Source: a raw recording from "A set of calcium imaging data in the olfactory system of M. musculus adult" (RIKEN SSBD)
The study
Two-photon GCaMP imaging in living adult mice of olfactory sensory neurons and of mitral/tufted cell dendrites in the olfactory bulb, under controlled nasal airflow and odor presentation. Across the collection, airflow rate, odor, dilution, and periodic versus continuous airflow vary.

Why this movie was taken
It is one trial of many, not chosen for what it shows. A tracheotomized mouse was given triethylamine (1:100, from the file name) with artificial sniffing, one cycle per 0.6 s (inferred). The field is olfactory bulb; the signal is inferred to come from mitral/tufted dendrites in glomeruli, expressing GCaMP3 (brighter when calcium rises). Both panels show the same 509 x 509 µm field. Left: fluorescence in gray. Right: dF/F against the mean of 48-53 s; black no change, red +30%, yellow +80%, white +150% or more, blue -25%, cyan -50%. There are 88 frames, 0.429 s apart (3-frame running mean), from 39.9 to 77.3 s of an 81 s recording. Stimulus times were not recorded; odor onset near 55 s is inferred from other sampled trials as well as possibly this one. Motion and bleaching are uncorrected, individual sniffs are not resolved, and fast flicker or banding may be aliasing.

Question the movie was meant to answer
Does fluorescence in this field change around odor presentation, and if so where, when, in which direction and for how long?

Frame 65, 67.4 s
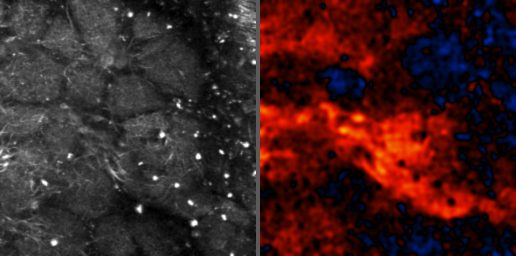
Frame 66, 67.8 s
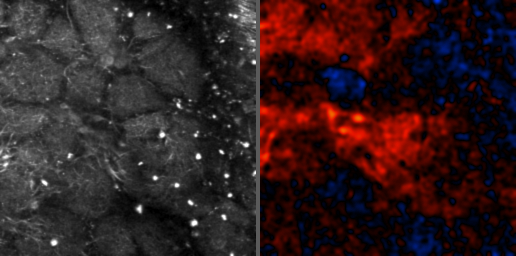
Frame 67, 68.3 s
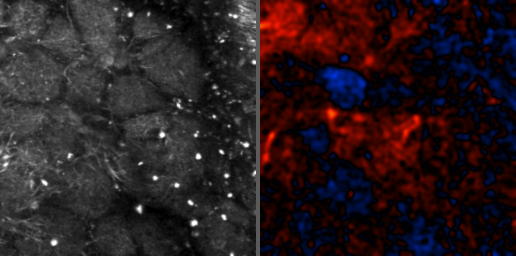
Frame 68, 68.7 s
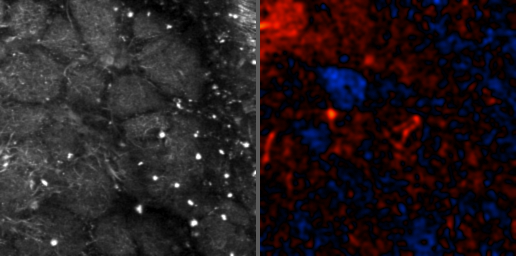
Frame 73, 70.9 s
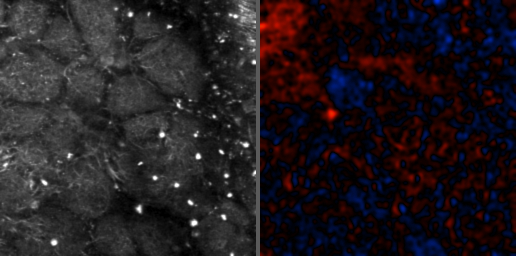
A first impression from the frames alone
A cell-sized focus stays active for seconds after the odor, on nearly the same time course as the adjacent suppression. Seen: when the surrounding tufts fall to near reference, this focus stays near 40-50% from 68.3 to 70.9 s and then fades by about 74.7 s. The adjacent round neighbour is suppressed over the same period and recovers as the focus fades. GCaMP3 normally clears faster than this, so continued firing is likely. Inference: the focus may be part of the circuit that maintains the suppression, either an inhibitory juxtaglomerular cell or a tufted cell driving such interneurons. The match in timing is a coincidence of two traces in one trial and does not show causation.

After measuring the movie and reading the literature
One cell-sized spot outlasts the odor response
In one recording from a mouse smell centre, one cell-sized spot stayed active about 4 seconds after its bright neighbours switched off, while a round cluster beside it dimmed and recovered at a similar time, but nothing shows that the one causes the other.

The tests that would establish a circuit (repeat trials, cell identity, silencing) cannot be run here. The evidence is one focus, one neighbour and one odor presentation.

The focus is real. At the border between the strongly activated band and a round glomerulus, a patch about 19 x 14 µm stays near +80% from 67.0 to 69.1 s and is half gone at 71.45 s. The active tufts fall from 67 s with a time constant of 0.88 s, as does a soma-like body about 20 µm away (0.79 s) and the rest of the streak that carries the focus. Drift is at most a quarter pixel, reference bodies are steady, and nothing saturates. The 3-frame running mean blurs edges by about a second and cannot create a patch lasting four. The dF/F reference window cannot either: the patch is also seen in fluorescence, and the same detector finds no regions in five pre-odor windows.

Continued calcium entry is the likeliest cause. The trace is flat and then falls, whereas the same site falls at about 0.36 per second at other times, and tuft-driven linear filters under-predict it. Firing itself is not seen. Nonlinear buffering and residual odor remain open. Whether there is an added offset response depends on the neuropil assumed: none without subtraction, a clear rise at a fraction of one half.

The link to the neighbour is not shown. The neighbour is excited at onset, about -5% late in the odor, then -15%, recovering by half at 71.18 s. The correlation of -0.97 describes two smooth recoveries; with slow trend removed it is -0.10, and noise alone leaves the half-times uncertain by more than a second. Twelve of 20 other persistent regions have half-times within a second of the neighbour's. Against this reading, the focus has the strongest correlation of all 21 regions, just ahead of the non-adjacent upper-left area, and only 3 of the other 20 reach -0.90. The suppression itself is not general: of five negative regions, three do not follow it. So a field-wide post-odor state is not shown either, only several regions with overlapping timing. During the odor the focus is at least as active while the neighbour is hardly suppressed, and they covary positively, which argues against simple inhibition by this cell.

The nearest opened paper, PMC13066794, reports persistent post-odor activity in mitral/tufted glomeruli; PMC3578271 reports OFF and inhibited juxtaglomerular cells. What is left as new is this single sub-glomerular instance. The source paper was not found, so whether it shows the focus is unknown.

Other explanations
1. The focus drives or maintains the suppression. For: adjacent; r=-0.97; strongest match of 21 persistent regions. Against: detrended r=-0.10; pre-odor r=-0.03 with shift-null SD 0.24, a weak test; within the odor they covary positively (+0.62 raw; +0.52 detrended; no null was computed for these); the focus is as strong or stronger during odor, when the neighbour is hardly suppressed; the upper-left area, not adjacent, matches nearly as well (-0.94, half 71.6 s). About 10%; not excluded.

2. Slow nonlinear calcium clearance or buffering in this cell. For: one site only; GCaMP3 is nonlinear. Against: plateau then fall, faster falls at the same site, failed linear filters. About 15%.

3. Inhibitory juxtaglomerular cell. For: size, border position. Against: inferred M/T label. No morphology or marker. About 10% as cell type.

4. Residual odor feeding a sensitive parent glomerulus. For: the upper-left area persists with the same half-time and r=0.98 to the focus. Against: strongly driven tufts switch off promptly; stimulus times unrecorded. About 25%; it would be a cause of the best explanation rather than an alternative to it.

5. Motion, focal shift, bleaching or display. Against; both panels show it. Axial shift is not measured directly, but neighbouring structures on the same streak return to baseline. About 2%.

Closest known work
Nearest: PMC13066794 (opened passages). Same: two-photon imaging of mitral/tufted dendrites in mouse glomeruli; activity after odor persists for seconds and is anticorrelated with ON activity. Differs: glomerular ROIs, GCaMP6f, awake, other odors. Left as new: only this instance, one sub-glomerular focus active both during and after odor, next to an after-suppressed round glomerulus.

PMC3578271 (opened passages): ON, OFF and INHIBITED juxtaglomerular neurons in vivo, some with rebound. Differs: synthetic dyes, typically 2 s pulses; no seconds-long ON-plus-after response paired with after-suppression in the passages read.

PMC4219419 (opened passages): mitral cells occasionally show off-responses, rare in glomerular interneurons, none in almost 1000 external tufted cell-odor pairs. This weighs against those two types only if the focus has an offset component, which is undecided.

PMC6597857 and PMC8059884 (search abstracts only): diverse dynamics across cell types and of glutamate drive; context.

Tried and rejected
Rejected as causes: drift (about 1% effect), bleaching, saturation, slow linear indicator decay driven like the tufts.

Weakened on rechecking: my first argument that many separate places match the neighbour used 92 overlapping tiles dominated by the upper-left area. With connected regions, 12 of 20 match in half-time but only 3 of 20 in correlation at -0.90 or stronger. The claimed rise at offset vanishes without neuropil subtraction.

Uninformative: pre-odor coupling (traces near noise); exponential fits to the recoveries (unstable offsets). Not possible: trial covariation, since no other movie is listed.

